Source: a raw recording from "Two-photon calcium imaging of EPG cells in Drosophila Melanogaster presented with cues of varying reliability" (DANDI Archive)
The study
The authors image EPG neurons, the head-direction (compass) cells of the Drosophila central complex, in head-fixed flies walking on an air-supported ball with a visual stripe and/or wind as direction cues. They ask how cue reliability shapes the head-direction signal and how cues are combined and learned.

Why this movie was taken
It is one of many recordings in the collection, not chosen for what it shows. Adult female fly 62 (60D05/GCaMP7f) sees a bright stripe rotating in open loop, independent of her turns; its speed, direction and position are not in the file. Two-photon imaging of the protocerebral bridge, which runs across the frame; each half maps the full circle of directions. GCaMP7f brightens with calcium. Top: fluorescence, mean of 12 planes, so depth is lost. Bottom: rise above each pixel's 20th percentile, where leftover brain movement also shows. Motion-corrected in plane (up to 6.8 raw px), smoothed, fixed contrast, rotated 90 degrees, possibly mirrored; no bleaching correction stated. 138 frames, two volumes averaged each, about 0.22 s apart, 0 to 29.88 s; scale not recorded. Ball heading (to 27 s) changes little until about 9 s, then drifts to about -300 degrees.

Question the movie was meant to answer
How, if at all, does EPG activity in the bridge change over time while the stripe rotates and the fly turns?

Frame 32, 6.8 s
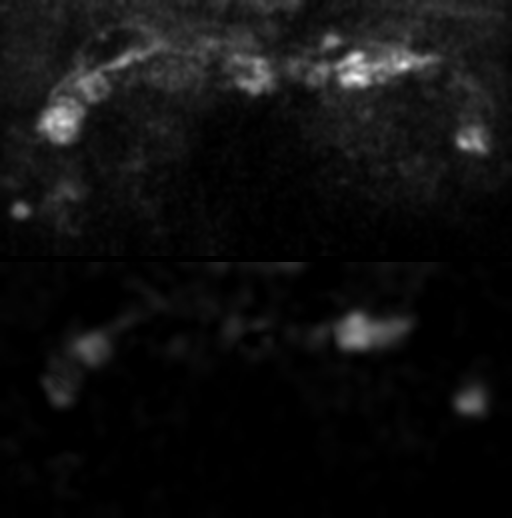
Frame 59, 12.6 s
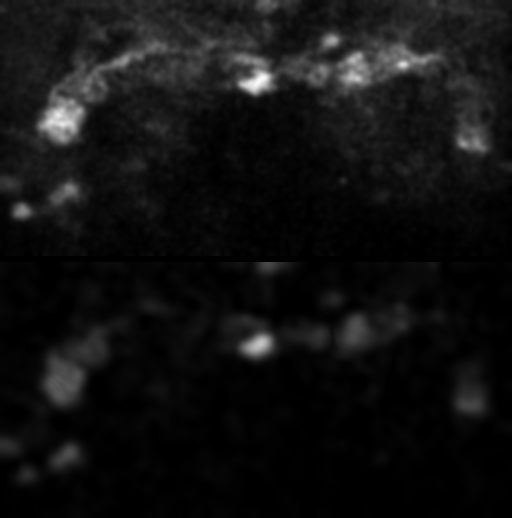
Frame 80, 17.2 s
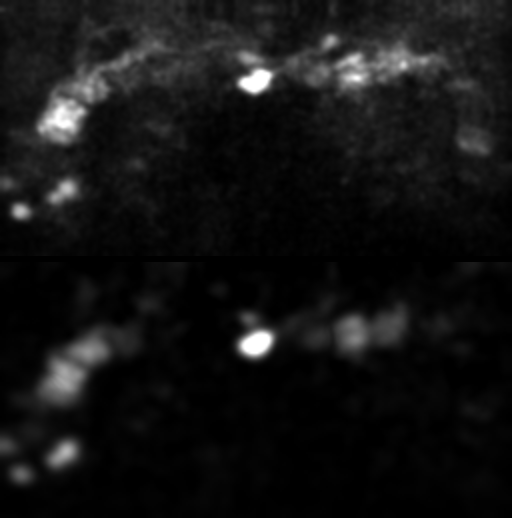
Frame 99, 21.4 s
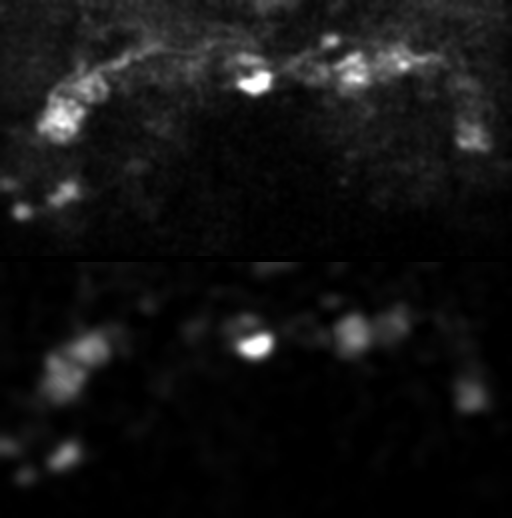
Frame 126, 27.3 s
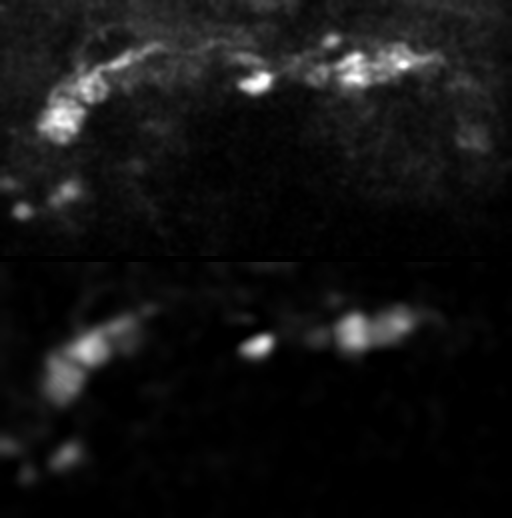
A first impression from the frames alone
A weak signal may finish the circuit of the ring while the main bump falls back. Seen: the opposite lateral end brightens as forward swings end (13.5, 14.4, 20.3, 21.4 to 22.0 s). A faint arc just above the midline spot is visible at those times, and the kymograph shows it as pulses on roughly the same beat, fading in forward phases. Known: these two sites represent nearly the same direction, so together they could be two copies of one signal on the far side of the wrap. Inference: the rocking may be the sum of a strong held bump and a weak visual bump that goes all the way round with the stripe. A short backward overshoot would look similar, and the arc lies next to a spot that may move in depth.

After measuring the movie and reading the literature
Early far-side pulses as a fly's compass rocks
While a stripe circled a fly, the main spot of activity in her compass rocked about every 1.9 seconds, and in 11 of 12 beats one far-side site peaked before the main spot had finished retreating; no signal was found going all the way round.

Two tests went against the larger claim. No advancing ridge crosses the middle glomeruli: L5-L3 and R6-R7 peak with the main bump and keep no beat-locked remainder when it is regressed out. And models with or without a weak rotating wave predict held-out beats equally badly. The reversal test cannot be run because stripe direction and position are not recorded.

What remains is narrower. EPG neurons hold heading as a calcium bump, copied in each half of the bridge. From about 6 s this fly's bump is strong but rocks between L8/R1-R2 and L7/R3-R5 every 1.9 s. All four other open-loop movies have this period, one of them weakly; the one closed-loop movie does not. I infer that the stripe sets it; speeds of 180 and 200 deg/s bracket it.

The first reader's two sites do brighten as the bump falls back. The lateral end R8 pulses at the beat when landmarks barely do. The arc is weak evidence, as it mostly follows a touching bright spot.

R8 does more than mark the turning point. It peaks about 0.3 s before L8 and R1, in 11 of 12 beats, and L2 tends to be earlier still. The lead holds with other boxes around R8. A one-bump model did not reproduce it. In some frames a patch near L3, beyond a dim gap, is lit while the bump is forward, though it stays in place. Against this, two beats have no lead, including the one with the clearest patch; frames 103-129 show none; and R8 is nearly in phase with the bump before 6 s.

R8 is also early in 2 of 4 other open-loop movies, one from the same fly, so two flies in all. Fly 66 shows a travelling wave of opposite sign, and fly 65 could not be read.

Could the processing make this? Averaging 12 planes may merge neurites at different depths into the patch or arc. Averaging two volumes gives 0.22 s frames, so the lead is about 1.5 frames, larger than the 0.11 s of one volume but estimated by interpolation. R8 and R1 are not clipped; the midline spot is. The clip holds 12 usable beats.

The nearest opened paper, PMC9729112, rotates a bar ten times more slowly. The source's Extended Data Fig. 7 uses this stimulus and could not be seen.

Verdict: early far-side activity is real in this movie; a second bump finishing the circuit is not shown, and its visual origin is untested.

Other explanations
1. One bump that overshoots backward across the wrap and changes size or shape (about 35%). L1, R8, L8 and R1 are ring neighbours, so far-side light is expected. For: the movie is nearly a standing wave (index 0.01-0.36, sign unstable between half-clips); a size-changing bump has the best in-sample fit among one-bump models (5.8% unexplained) and predicts held-out beats as well as the others. Against: it gives R8 a lead of 0.00 in-sample and 0.05 and 0.00 in the two folds, against 0.145 observed; and R8 or the L3 patch is lit while the bump is forward in frames 55-57 and 83-85.

2. A single bump circling every beat with position-dependent gain (about 7%). For: fly 66. Against: 18.7-22.9% unexplained in-sample.

3. Release of inhibition, or local activity, at fixed far-side columns without a wave (about 10%). For: the L3 patch stays put and the middle shows no ridge. Against: L2 and R8 differ in phase.

4. Motion, depth shift or light spread (about 3% for R8; likely for much of the arc). Against for R8: beat-poor landmarks, small landmark movement and robustness to the box.

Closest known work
PMC9729112 (opened, passages only) is nearest: a bar rotating in open loop at about 18 deg/s; single EPG neurons respond each cue cycle, and pairing with ExR2 activation increases the cue's influence on the map. Same: rotating cue against the internal map. Differs: ten times slower; one bump position is described. Left as new: early activity at the far lateral glomerulus during a fast cue.

PMC12321575 (opened, passages only): same data and stimulus; no far-side signal in the text read.

PMC5440168 (opened, passages only): two EPG bumps in the bridge, one per half; copies of one bump, not two in one half.

PMC9286743, PMC9584540, PMC11365315 (abstract openings only): ring attractor models of path integration, multiple bumps and cue conflict.

Work on bump jumps versus flow was recalled, not found, so not tested.

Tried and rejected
- In-sample model comparison as support for a rotating wave: withdrawn, because held-out beats do not separate the models. A check fits were trapped in local minima.
- Direction index for the main movie: small and unstable, so not used as support.
- The arc as independent evidence: mostly follows the clipped bright spot.
- Motion as the cause of R8: not supported.
- Cross-correlation before 6 s: edge-of-range lags, uninformative.
- Block-sign counts for L2 in a check: unreliable, as its lag is near half a cycle; summed phase used.
- Phase winding in the closed-loop movie: band-passed noise, no power there.

